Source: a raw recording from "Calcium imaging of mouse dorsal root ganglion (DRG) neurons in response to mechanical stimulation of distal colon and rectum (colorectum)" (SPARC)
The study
Mouse colorectum, spinal nerves and T12 to S1 ganglia were kept alive together ex vivo in Krebs solution at 32–34°C. The authors recorded how sensory neurons respond to mechanical and chemical stimulation of the attached colorectum, and where in the ganglia the responding neurons lie.

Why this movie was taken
It is one of many recordings made to find colon-serving neurons, a small share of each ganglion. It shows the L2 ganglion of mouse 20201009 (saline group). VGLUT2 neurons express the calcium sensor GCaMP6f (brighter when calcium rises); widefield. The file name says distension, graded from 15 to 60 mmHg; onset times are not recorded. "Lyr2" may mean a second focal layer (unsure). Left: fluorescence, reduced in size. Right: the aligned field, each spot's rise over baseline relative to its surroundings (black none, white 7%), lightly smoothed; whole-field changes are hidden, and movement, focus shifts or debris can light it up. Rings or crescents when tissue shifts are probably dust. The 175 frames are one in 7 of 1225, so brief events can be missed. Scale and frame times are unknown; complete recordings last about 30 to 35 s.

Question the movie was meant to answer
Does calcium change in any neurons of this ganglion during colorectal distension, and if so where, when and for how long?

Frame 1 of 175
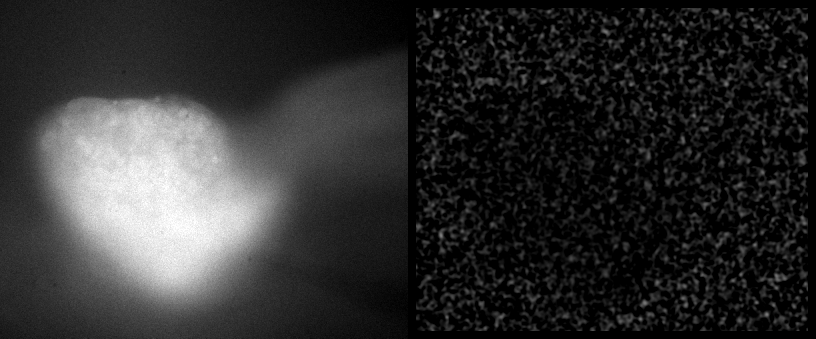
The L2 dorsal root ganglion is at rest here, with no neuron showing a calcium rise above its neighbours. Its body glows with baseline GCaMP6f in VGLUT2 neurons. Single rounded cell bodies can be made out mainly near one margin, while the thicker, brighter middle blurs together out-of-focus cells. A dimmer trunk, probably spinal nerve or root, leaves one flank carrying their axons.

Each sensory neuron has one stem axon that splits, one branch running to the periphery and the other to the spinal cord. From other work, colon afferents at this level travel mostly in the lumbar splanchnic nerves. Stretching the gut wall opens mechanosensitive channels in their endings, and the spikes that follow can invade the soma, where voltage-gated channels admit calcium. GCaMP6f then brightens quickly and, in DRG somata, usually returns to baseline within 1–2 s [PMC6513768], so a train of spikes should look like a sustained, soma-sized spot. Distension tests which cells do this, and few should, since most L2 neurons serve other tissues.

The change map holds only fine grain, which is camera noise: it is weaker over the bright ganglion than off it, the opposite of what active neurons would give. Steady firing already in the baseline would not show, so "quiet" means no new activity.

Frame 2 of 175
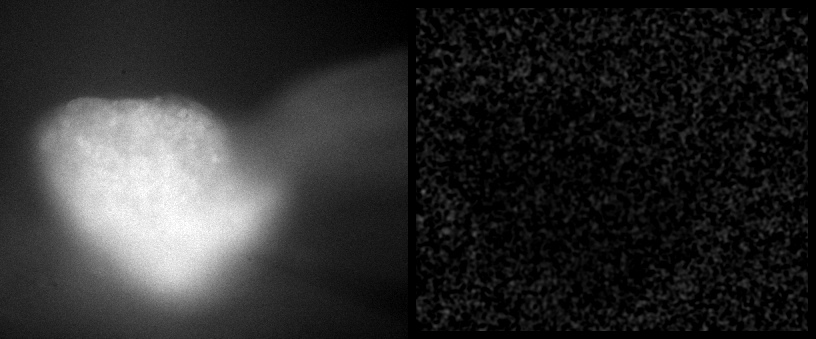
The ganglion's neurons stay quiet over this interval: no cell body gains calcium relative to its neighbours, and the baseline GCaMP6f glow of the somata and the axon trunk looks the same. The grain in the change map becomes fainter, but it does so across the whole field, including the area beyond the ganglion where there are no neurons, and the fluorescence itself is no less noisy. It is therefore not a sign of cells falling silent; the very first frame simply has fewer neighbours to be averaged with.

The step is short, probably about 0.2 s if this recording has the usual length. A spike train starting within it could already show, because GCaMP6f brightens within tens to hundreds of milliseconds, but a single spike in a deep, blurred soma might not. Either the colorectum has not yet been stretched, or no afferent in view has been driven strongly enough to show; with no onset time, these frames cannot separate the two.

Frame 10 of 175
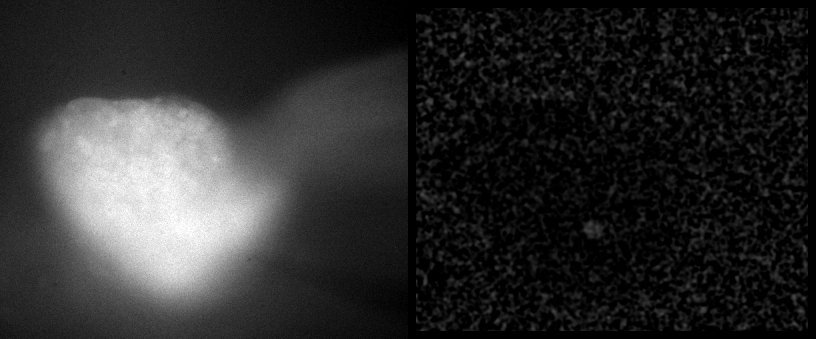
One neuron in the thick, blurred middle of the ganglion is probably beginning to fire. A single compact patch, roughly soma-sized, gains GCaMP6f signal there. It is absent through frame 7, barely above the grain at frame 9 and clear at frame 10, so calcium climbs over a few tenths of a second at most, if the recording has the usual length. Growth at a fixed place, with no paired dark edge or shift of the ganglion's outline, favours calcium entry during spikes over movement or debris, though two frames are thin evidence.

The rise is only a small part of the 7% scale, but out-of-focus glow from neighbouring cells adds to the baseline and probably dilutes a larger change. The surrounding neurons stay quiet, as expected if few L2 cells serve the colon. Distension could be driving this cell, but spontaneous firing is equally possible; whether the signal lasts should help.

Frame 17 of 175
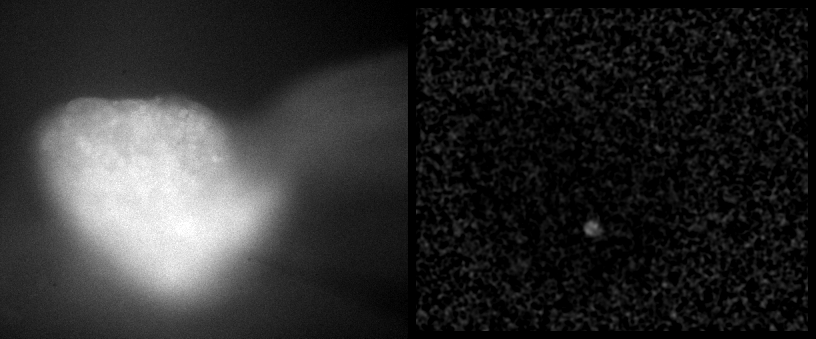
The same neuron keeps firing, most likely with renewed drive at the end of this interval. Its GCaMP6f signal stays at one fixed, soma-sized place, dims slightly through frames 12 and 13, then climbs from frame 15 to its strongest level so far at frame 17. The dip is close to the noise, but the later gain holds over three frames. Calcium left over from one early burst should only decline as pumps and mitochondria clear it, so a rise needs fresh entry, probably from more or faster spikes.

The ganglion's outline holds still and the patch gets clearer without moving, which strengthens the case for a calcium response over movement or debris.

The signal has now lasted over a second, if the recording has the usual length. A slowly adapting colon afferent under rising pressure would do this, but ongoing spontaneous firing still fits. No other neuron joins in, so any drive is selective.

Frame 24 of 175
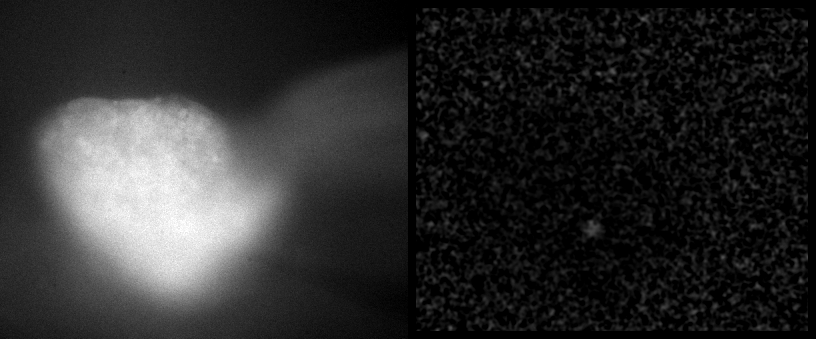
The active neuron is probably firing less than at its peak, so calcium is being cleared faster than it enters. Its GCaMP6f signal stays close to its peak from frame 17 through 21, then falls by roughly a third to a weaker but still distinct patch at frames 23 and 24, at the same place. The ganglion's outline does not move, so a focus shift is unlikely.

This drop takes about half a second if the recording has the usual length. Pumps, uptake into internal stores and the indicator's own unbinding could produce it once spikes become sparser, and the large remainder leaves room for continued, slower firing. Adaptation of a stretch-sensitive ending under steady pressure would look like this; in other work splanchnic colon afferents adapt faster than pelvic ones [PMC6288476]. The waning of a spontaneous burst would look the same. The decline weakens the rising-pressure idea without excluding it, because afferents can adapt. No other neuron clearly rises above the noise.

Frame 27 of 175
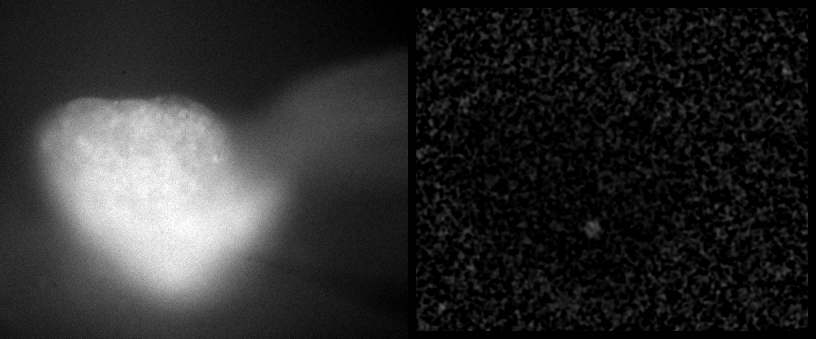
The active neuron's calcium has nearly stopped falling and is holding at more than half of its peak rise, so it is probably still firing, only more slowly. Its GCaMP6f patch stays at the same place with nearly the same brightness from frame 24 through 27; the small differences between frames are within the noise. This weakens the idea that the cell had fallen silent, because clearance alone should have kept dimming it over these roughly 0.6 s, if the recording has the usual length. A slow tail is still possible: in DRG neurons a shoulder on the falling phase marks calcium buffering by mitochondria [PMC3481352], which release what they took up.

A reduced but maintained level is what a partly adapted, stretch-sensitive ending would give under steady pressure, though slow spontaneous firing fits too. No other neuron rises above the noise.

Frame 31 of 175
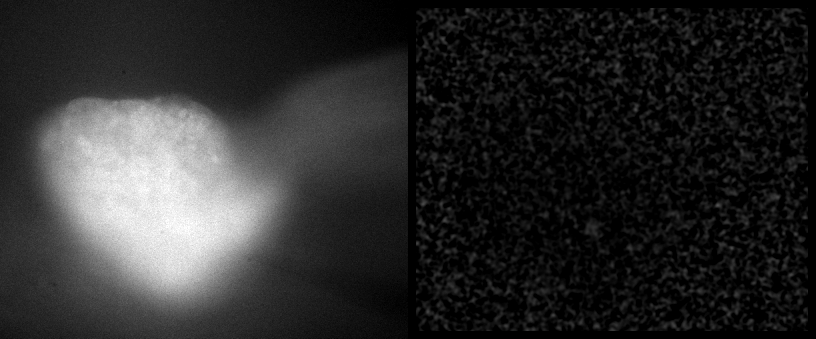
The active neuron is probably firing less again, and its calcium is falling toward baseline without having reached it. Its GCaMP6f patch holds through frames 28 and 29, then weakens at frames 30 and 31 to about a third of its peak rise, while the ganglion's outline stays still. A hold followed by a drop over about 0.4 s, if the recording has the usual length, fits spikes that maintained the level and then became sparse. It does not exclude a slow mitochondrial tail, because a shoulder that ends in a final fall is also what released mitochondrial calcium gives.

The whole episode has lasted roughly 4 s. Continued adaptation of a stretched ending could end it this way, as could a pressure change or the end of a spontaneous burst; without pressure timing, the ending does not identify a colon afferent.

A second neuron may admit a little calcium: a very faint patch shows around frames 28 and 29 where the resolved cells meet the blurred middle, too near the grain to count as an event.

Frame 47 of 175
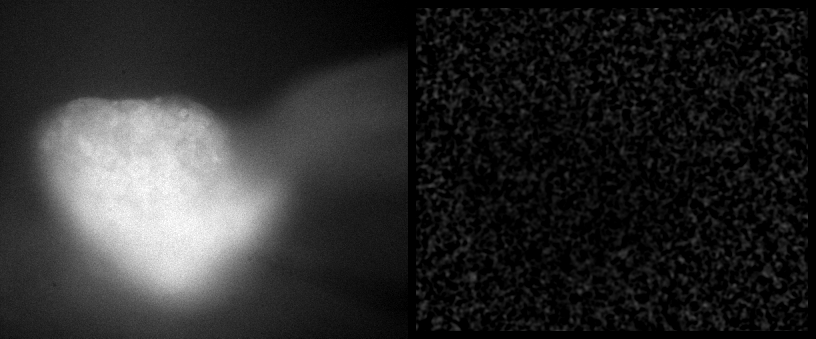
The active neuron returns to its resting calcium level and stays there. Its GCaMP6f patch lingers at about a third of its peak rise through frame 34, then fades, and from about frame 37 through 47 nothing at that place stands out from the grain, roughly 2 s if the recording has the usual length. Its pumps have therefore cleared the load, and any remaining spikes are too few to show. The full return, with the ganglion's outline still in place, also argues against a lasting focus shift as the source of the earlier signal.

No second burst follows so far, so there is no sign of regular, repeated spontaneous bursting, although the wait is short. If the distending pressure is still on or rising, this ending has adapted or was never driven by the colon; if it has been released, silence is expected. The very faint patch near the resolved cells does not come back, so this single cell remains the only clear candidate.

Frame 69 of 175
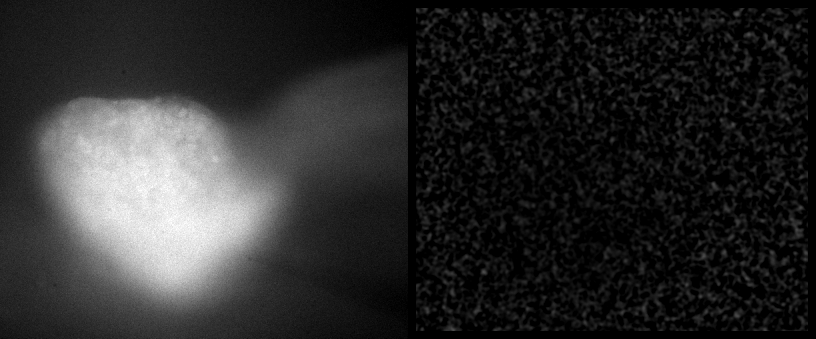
The neuron that fired earlier probably fires again briefly and weakly, and the rest of the ganglion stays quiet. A very faint, soma-sized GCaMP6f rise returns at exactly its place from about frame 52 to 58, roughly 1.3 s if the recording has the usual length, and is gone by frame 60. It is only about a quarter of the early peak and close to the grain in any one frame, but it holds one spot for several frames while the ganglion stays put. A few spikes would do this, since each admits calcium that takes a second or two to clear.

From frame 60 through 69 no neuron stands out. The grain is no stronger over the ganglion than around it, so another sustained rise like the first should have been visible; single spikes could still have been missed.

The cell has therefore not fallen wholly silent. Sparse, irregular spontaneous spikes would fit, as would a weak response to a pressure step, but a colon afferent that signals rising pressure ever more strongly should have done more than this.

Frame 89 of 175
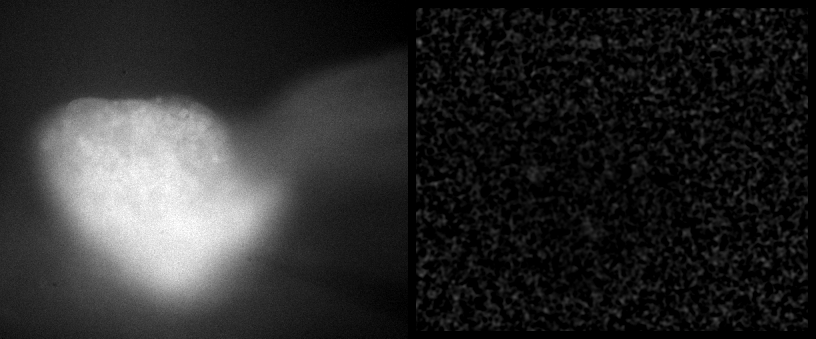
A second neuron in the ganglion has probably begun to fire at a low rate, ending the quiet period. A faint, roughly soma-sized patch of GCaMP6f signal appears at frames 81 and 82, weakens, and is clearer from frame 86 to 89, where the well-resolved cells give way to the blurred middle. That is several cell widths from the neuron that fired first. It is only slightly above the grain, but it keeps one place for over a second, if the recording has the usual length, while the ganglion's outline stays still. That favours sparse, continuing spikes over noise, although a slight focus change could still contribute.

The first neuron probably adds a small transient of its own. A weaker patch appears at its place at frame 87, is clearest at 88 and already fading at 89, the quick rise and slower fall expected of one or a few spikes.

The two cells are thus briefly active together. Recruitment at a higher pressure step would produce late activity like this, as would independent spontaneous firing. All other neurons remain quiet.

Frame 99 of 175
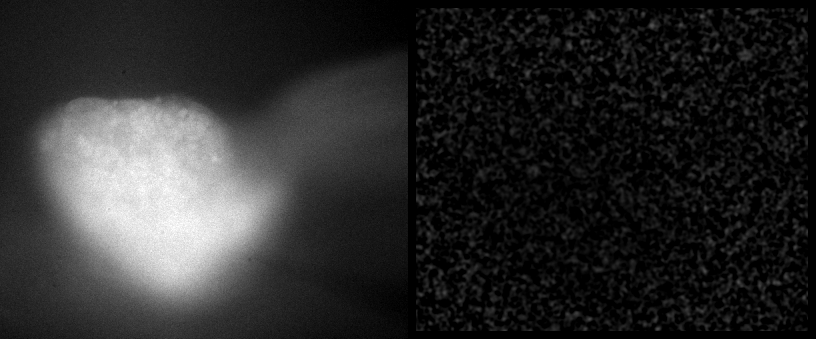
The border neuron, between the resolved cells and the blurred middle, keeps firing sparsely with a fluctuating rate. Its faint GCaMP6f patch weakens into the grain from frame 91 to 95, strengthens again at the same place from 96 to 98, and is fainter by frame 99. A few spikes at a time would look like this: each transient in a DRG soma fades within 1–2 s [PMC6513768], so sparse spikes give a low, uneven level rather than separate flashes. Return to one fixed, soma-sized place favours a real cell, although in any single frame it is hardly stronger than stray blobs of noise elsewhere.

The small transient in the neuron that fired first dies away by about frame 92 and does not return, as expected if only one or a few spikes caused it.

No neuron shows a sustained rise like the early episode, so these roughly 2 s, if the recording has the usual length, give no clear sign of strong afferent drive.

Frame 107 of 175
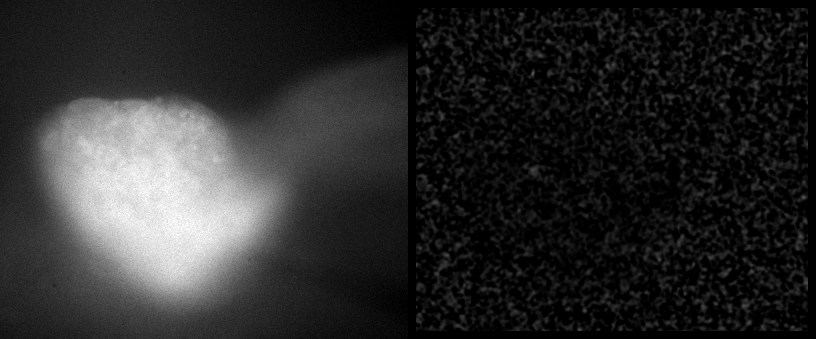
The border neuron is probably firing at a low, fairly steady rate. Its faint, soma-sized GCaMP6f patch varies from frame to frame and is clearest at 104, but it stays above background throughout frames 99 to 107, always at the same place. Random noise should not keep choosing one spot, especially over the bright ganglion, where the grain is weaker than around it, so the apparent gaps are probably a small, maintained calcium rise dipping into the grain.

Sparse spikes that top up calcium about as fast as pumps remove it could hold this level. The whole ganglion slides very slightly, by under half a percent of its width, around frames 105 and 106, and the patch neither jumps nor grows with it, which argues against movement as its source. A slight focus offset on a bright cell remains possible.

No other neuron joins in, and this cell does not ramp up, so there is no sign of strong drive from rising pressure.

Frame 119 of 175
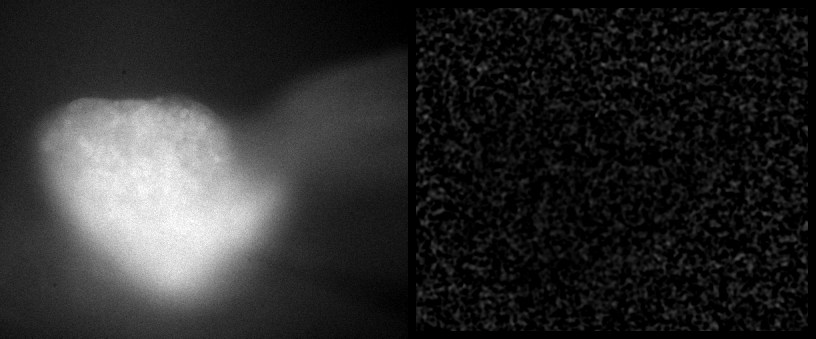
The border neuron has probably stopped firing, or fires too rarely to show. Its faint GCaMP6f patch, still present at frames 107 and 108, fades over 109 to 112 and cannot be picked out again through 119. A decline over several tenths of a second, followed by more than a second at background, if the recording has the usual length, fits pumps clearing a small load once spikes cease. This gap is longer and deeper than the earlier dips, so a weak but maintained run of firing has ended.

The ganglion keeps the slightly displaced position it took up around frame 106 while the patch disappears, so neither movement nor a fixed focus offset explains the patch well. No other neuron rises above the noise. If the colorectum is still being distended, no cell in view shows a sustained response; without pressure timing, this ending cannot be tied to adaptation or release.

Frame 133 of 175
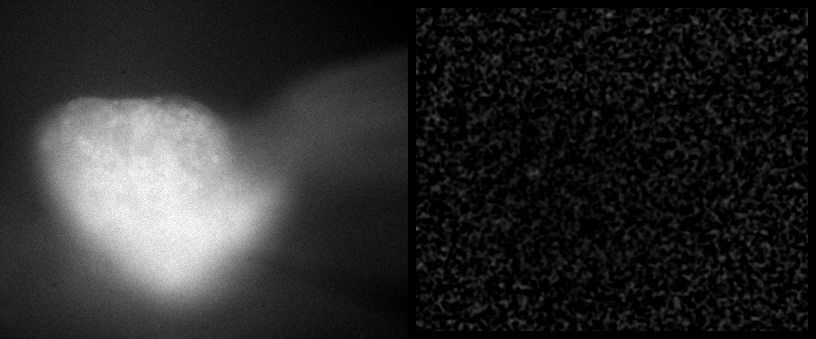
The border neuron has begun to fire weakly again. Its faint, soma-sized GCaMP6f patch is absent through about frame 121, returns at the same place at 123, persists to about 128, and after a brief dip is clear again from 131 to 133. The two stretches together last roughly 2 s, if the recording has the usual length, and look like its earlier low-rate firing: sparse spikes holding a small calcium rise. The dip around frames 129 and 130 falls where the whole ganglion slides back slightly to its former position, so it may not be a true pause. The patch appears before that slide and persists after it, which argues against movement as its cause.

A few brief blobs elsewhere, including one near the ganglion's flank at frame 126, do not behave like a cell. The neuron that fired first stays at rest. If distension is continuing, it is not driving any visible neuron strongly; a colon afferent firing sparsely, or lying too deep, could still go undetected.

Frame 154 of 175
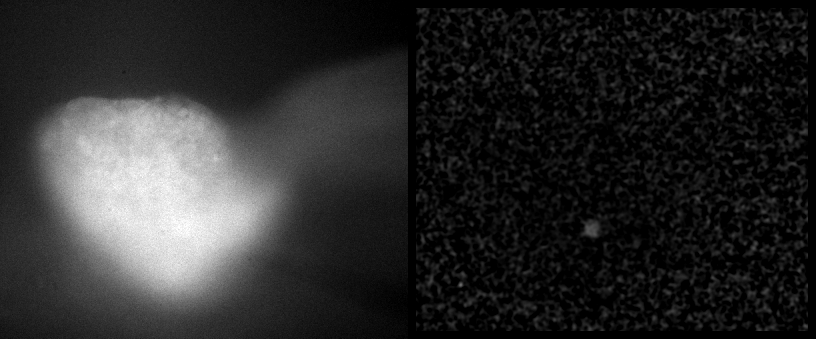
The neuron that produced the early burst has very probably begun to fire again. A compact, soma-sized patch of GCaMP6f signal stands clearly above the grain at frame 154, at the same place in the ganglion's blurred middle as that first episode. It is absent through frame 150, a trace at 151 and distinct from 152, so most of the calcium rise takes about half a second if the recording has the usual length. The ganglion's outline holds still and the patch has no dark partner, which favours spike-driven calcium entry over movement or drifting debris.

The cell had not been lastingly silenced by its earlier activity. A response to higher pressure or another spontaneous burst would both fit.

The border neuron's faint patch is still in place at 137 and 138 and fades into the grain over 139 to 142, ending its second run of low-rate firing. That run is over about 2 s before the first neuron fires, so no shared drive is evident here.

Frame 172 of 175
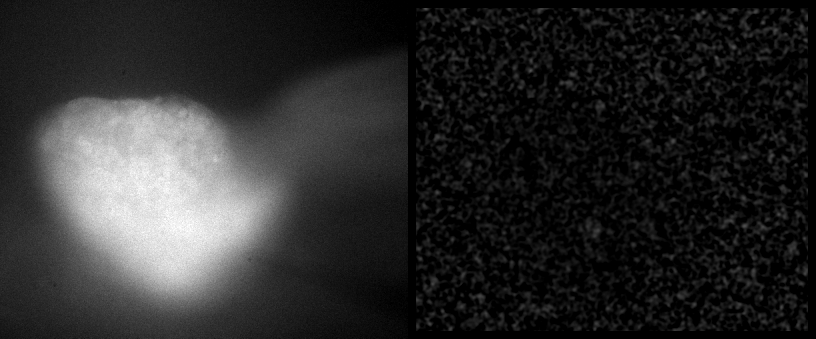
The reactivated neuron's burst peaks and then dies away in stages, so its firing probably slows rather than stopping at once. Its GCaMP6f patch is strongest at frame 155, loses about a third by 157, declines more slowly to 162, and then holds at a little over a third of its peak until about 167 before sinking almost into the grain at 170 and 171. A slight gain at 172, at the same place, could be a few new spikes. Holding one soma-sized spot throughout, with the ganglion's outline still, makes drifting debris unlikely.

The fall lasts roughly 3 s, if the recording has the usual length. In DRG somata GCaMP6f usually recovers within 1–2 s of a spike [PMC6513768], so sparse spikes probably maintained the late shoulder; slow release of stored calcium is the alternative. The early burst also had a reduced, drawn-out second phase. Adaptation under stretch, falling pressure and the end of a spontaneous burst all still fit. No other neuron rises above the noise, so the activity stays confined to very few cells.

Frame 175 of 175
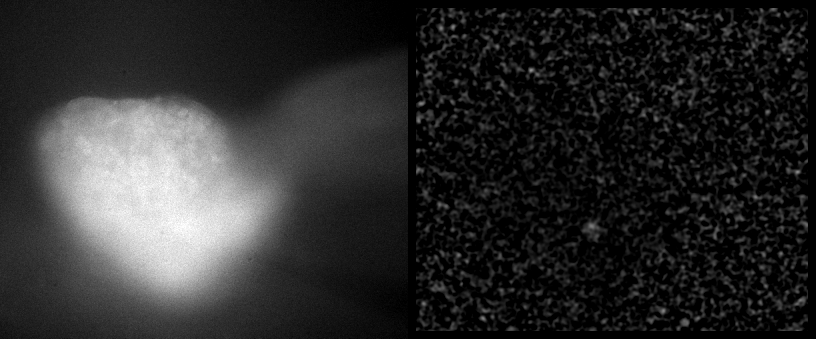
The same neuron is probably firing again as the recording ends. Its GCaMP6f patch, only a trace at frame 172, is stronger at 173 and 174 and clear at 175, at the same soma-sized place, while the ganglion's outline holds still. The whole field is grainier at 175, but the gain precedes that and exceeds the surrounding grain. Clearance alone can only lower calcium, so a rise needs fresh entry, probably from new spikes that began around frame 172.

Renewed firing so soon after the burst shows the ending was not lastingly silenced, and makes pressure release a weaker explanation for the preceding decline. Irregular bursting, spontaneous or stretch-driven, fits better. Over the whole recording only two neurons raise calcium detectably: this one, in two strong episodes of up to about 5 s, two brief weak ones and this last rise, and the border neuron, in two long weak runs, if the recording has the usual length. Without pressure timing, neither can be identified as a colon afferent.

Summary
The L2 ganglion holds the cell bodies of spinal sensory neurons, a few of which serve the colorectum. When the gut wall stretches, channels in their endings open; spikes can invade the soma, admit calcium and brighten GCaMP6f. Times assume a recording of about 30 to 35 s.

Nearly all neurons in view stayed quiet. One neuron in the blurred middle raised calcium from frames 8–10 (about 2 s), peaked near frame 18, held a reduced level around frames 23–29 and was at rest by about frame 37 (about 7 s). The same soma gave two weak, brief rises (frames 52–58 and 87–91), a second strong burst that rose at 151–155 (about 29 s) and faded over roughly 3 s with a late shoulder, and a new rise from 172 to the end. A second neuron, bordering the resolved cells, gave two long, weak rises at frames 81–110 and 123–141.

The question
The movie answers this partly. Calcium very probably rises in one neuron of the middle: frames 8–36 (roughly 5 s), 151–170 (roughly 4 s), and from 172 until the recording stops, with rises of about 2–3% at most. The border neuron (roughly 6 s and 4 s) stays below about 2% but is probably real, because its place is fixed, its signal does not follow the small shifts of the ganglion, and a patch at the same place appears in another distension recording of this ganglion at a different focal layer.

Whether distension caused any of this is not answered, because pressure onsets are unknown. In that other recording the middle neuron is almost silent early and fires strongly only in the last third, so its late activity repeats while its early burst does not. Late activity could therefore reflect higher pressure, and the early burst something spontaneous, but two recordings cannot settle this. Deep, brief or whole-ganglion responses could be missed.

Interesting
First, the middle neuron's strong episodes share a form: a peak, then a reduced shoulder before recovery. GCaMP6f in DRG somata usually recovers within 1–2 s [PMC6513768], so slower continued firing is likely, but mitochondrial calcium release can also leave a shoulder [PMC3481352]. I am fairly sure of the shape and unsure of the cause. Electrical recording from its axon would test it.

Second, this neuron fires strongly late in both recordings of the ganglion. Pressure-driven firing with a high threshold or irregular bursting could explain it. I am fairly sure it is the same cell and unsure of the drive. Pressure-synchronised repeats, recordings without distension, and cutting the splanchnic nerve would separate these causes.

Third, the border neuron's long, weak runs fall mostly while the middle neuron is quiet, overlapping only around frames 87–90. Separate drives or different thresholds could explain this. I am moderately sure it is a real cell and unsure of its target. Confocal or two-photon imaging of every frame, with retrograde tracer from the colorectum, would show whether both cells serve the colon.

